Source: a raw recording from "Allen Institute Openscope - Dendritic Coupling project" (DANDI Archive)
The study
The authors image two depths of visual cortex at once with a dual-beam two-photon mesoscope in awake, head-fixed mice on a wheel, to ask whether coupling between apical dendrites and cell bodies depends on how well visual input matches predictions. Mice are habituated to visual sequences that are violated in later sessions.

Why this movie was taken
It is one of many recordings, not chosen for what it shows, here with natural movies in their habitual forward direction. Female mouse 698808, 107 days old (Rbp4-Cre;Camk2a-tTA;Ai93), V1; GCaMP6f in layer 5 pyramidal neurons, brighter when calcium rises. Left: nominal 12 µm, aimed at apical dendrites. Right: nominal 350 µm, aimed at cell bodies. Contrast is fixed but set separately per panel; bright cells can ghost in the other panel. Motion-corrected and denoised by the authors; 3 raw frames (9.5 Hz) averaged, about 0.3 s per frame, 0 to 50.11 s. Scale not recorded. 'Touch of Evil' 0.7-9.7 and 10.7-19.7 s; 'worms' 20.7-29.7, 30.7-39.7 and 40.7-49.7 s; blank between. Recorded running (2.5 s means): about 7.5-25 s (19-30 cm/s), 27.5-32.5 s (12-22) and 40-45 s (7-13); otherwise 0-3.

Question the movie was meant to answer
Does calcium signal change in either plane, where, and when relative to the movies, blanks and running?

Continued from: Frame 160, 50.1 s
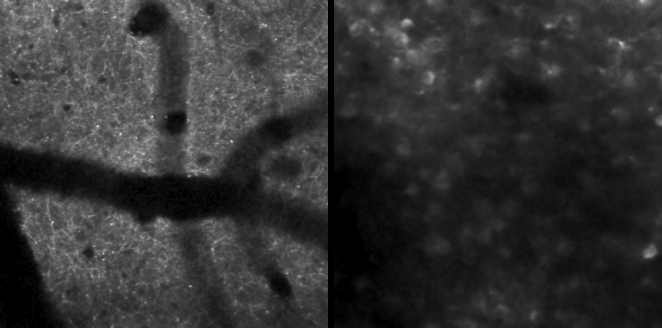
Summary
Layer 5 pyramidal neurons carry spikes from deep cell bodies and receive feedback in superficial apical tufts; GCaMP6f reports calcium in both. At rest, single somata and short tuft segments fired in brief bouts (2.5-6 s). Larger tuft events began at 7.9 s, near running onset, and reached about 4% of the tuft plane. Broad surges followed at 11.7 (14%), 22.1 (5%), 25.8 and 26.8 (4% each), 42.2 (5%) and 44.1 s (9%), with a small one at 31.2 s (under 2%), each clearing within about 2 s. Calcium filled whole forks while the vessels stayed still, which suggests regenerative dendritic events, from back-propagating bursts or dendritic calcium spikes, rather than a focus shift. The mesh between branches brightened too, by 5-20%, probably from unresolved or out-of-focus processes. Membership changed between surges. Somata joined selectively and took turns, often outlasting the tufts. Between about 32 and 41 s, and after 46 s, activity was sparse, mostly single somata with a few branches. By 50.1 s both planes were near their starting state, apart from a field-edge soma and a fading process.

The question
Largely answered as to where and when, not why. Calcium clearly changes in both planes: along separate branches beside the vessels, and in scattered somata (compare 0.0 with 11.7 and 42.2 s). The planes rise together at 11.7, 42.2 and 44.1 s, but diverge at 23.3, 36.9 and 46.6 s. A tuft rise began or peaked 0.5-1.5 s after four of five clip starts; only the first, at rest, lacked one. Activity patterns also repeated: in both planes, all four pairs of showings of the same clip matched best within 0.6 s of equal clip time, while pairs of different clips showed no comparable peak. Clip content or onset therefore shapes which cells are active. Broad surges fell within or beside running periods, but clips fill about 90% of the recording and running overlaps most clip starts, so running's share cannot be separated. Blanks held only sparse events. Unmatched cells and 0.3 s frames prevent assigning tuft-soma order.

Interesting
1. Tuft surges recruit many branches within a frame or two, then end while clip and running continue (12.9, 44.8 s). This could reflect a shared feedback or neuromodulatory drive cut short by inhibition or adaptation. Aberrant epileptiform events are a weaker alternative: in other work they were absent in this genotype unless Cre control was lost (0 of 11 against 4 of 4 mice, PMC5604087), which is unknown here. The timing is certain, the mechanism is not. Faster imaging while silencing feedback axons or dendrite-targeting interneurons would test it.

2. Parts of the response repeat with the worms clip. The same short tuft segments light within about 1.5 s of each start (22.1, 31.2, 41.3 s), and one edge-group soma starts to flare 5.5-5.9 s into each showing (26.2, 36.6, 46.6 s). This could be scene selectivity. Confidence is moderate: there are only three showings, and that soma also flares at other times, including 42.2 s and in the other clip. Many repeats, with scenes shuffled, would test it.

3. Somata flare strongly with little tuft calcium (36.9, 38.1, 46.6 s), and no tuft branch in view follows the brightest edge-group soma. Low arousal is an unlikely cause, since the same cell stayed bright from 13 to 15 s during running with the tufts almost silent, and in other work about 40% of somatic events failed to reach the tuft while running left the coupling unchanged (PMC6974354). Weak spread into the tuft, or a tuft out of view, would both fit. Sparse labelling and tracing each soma to its tuft would test it.

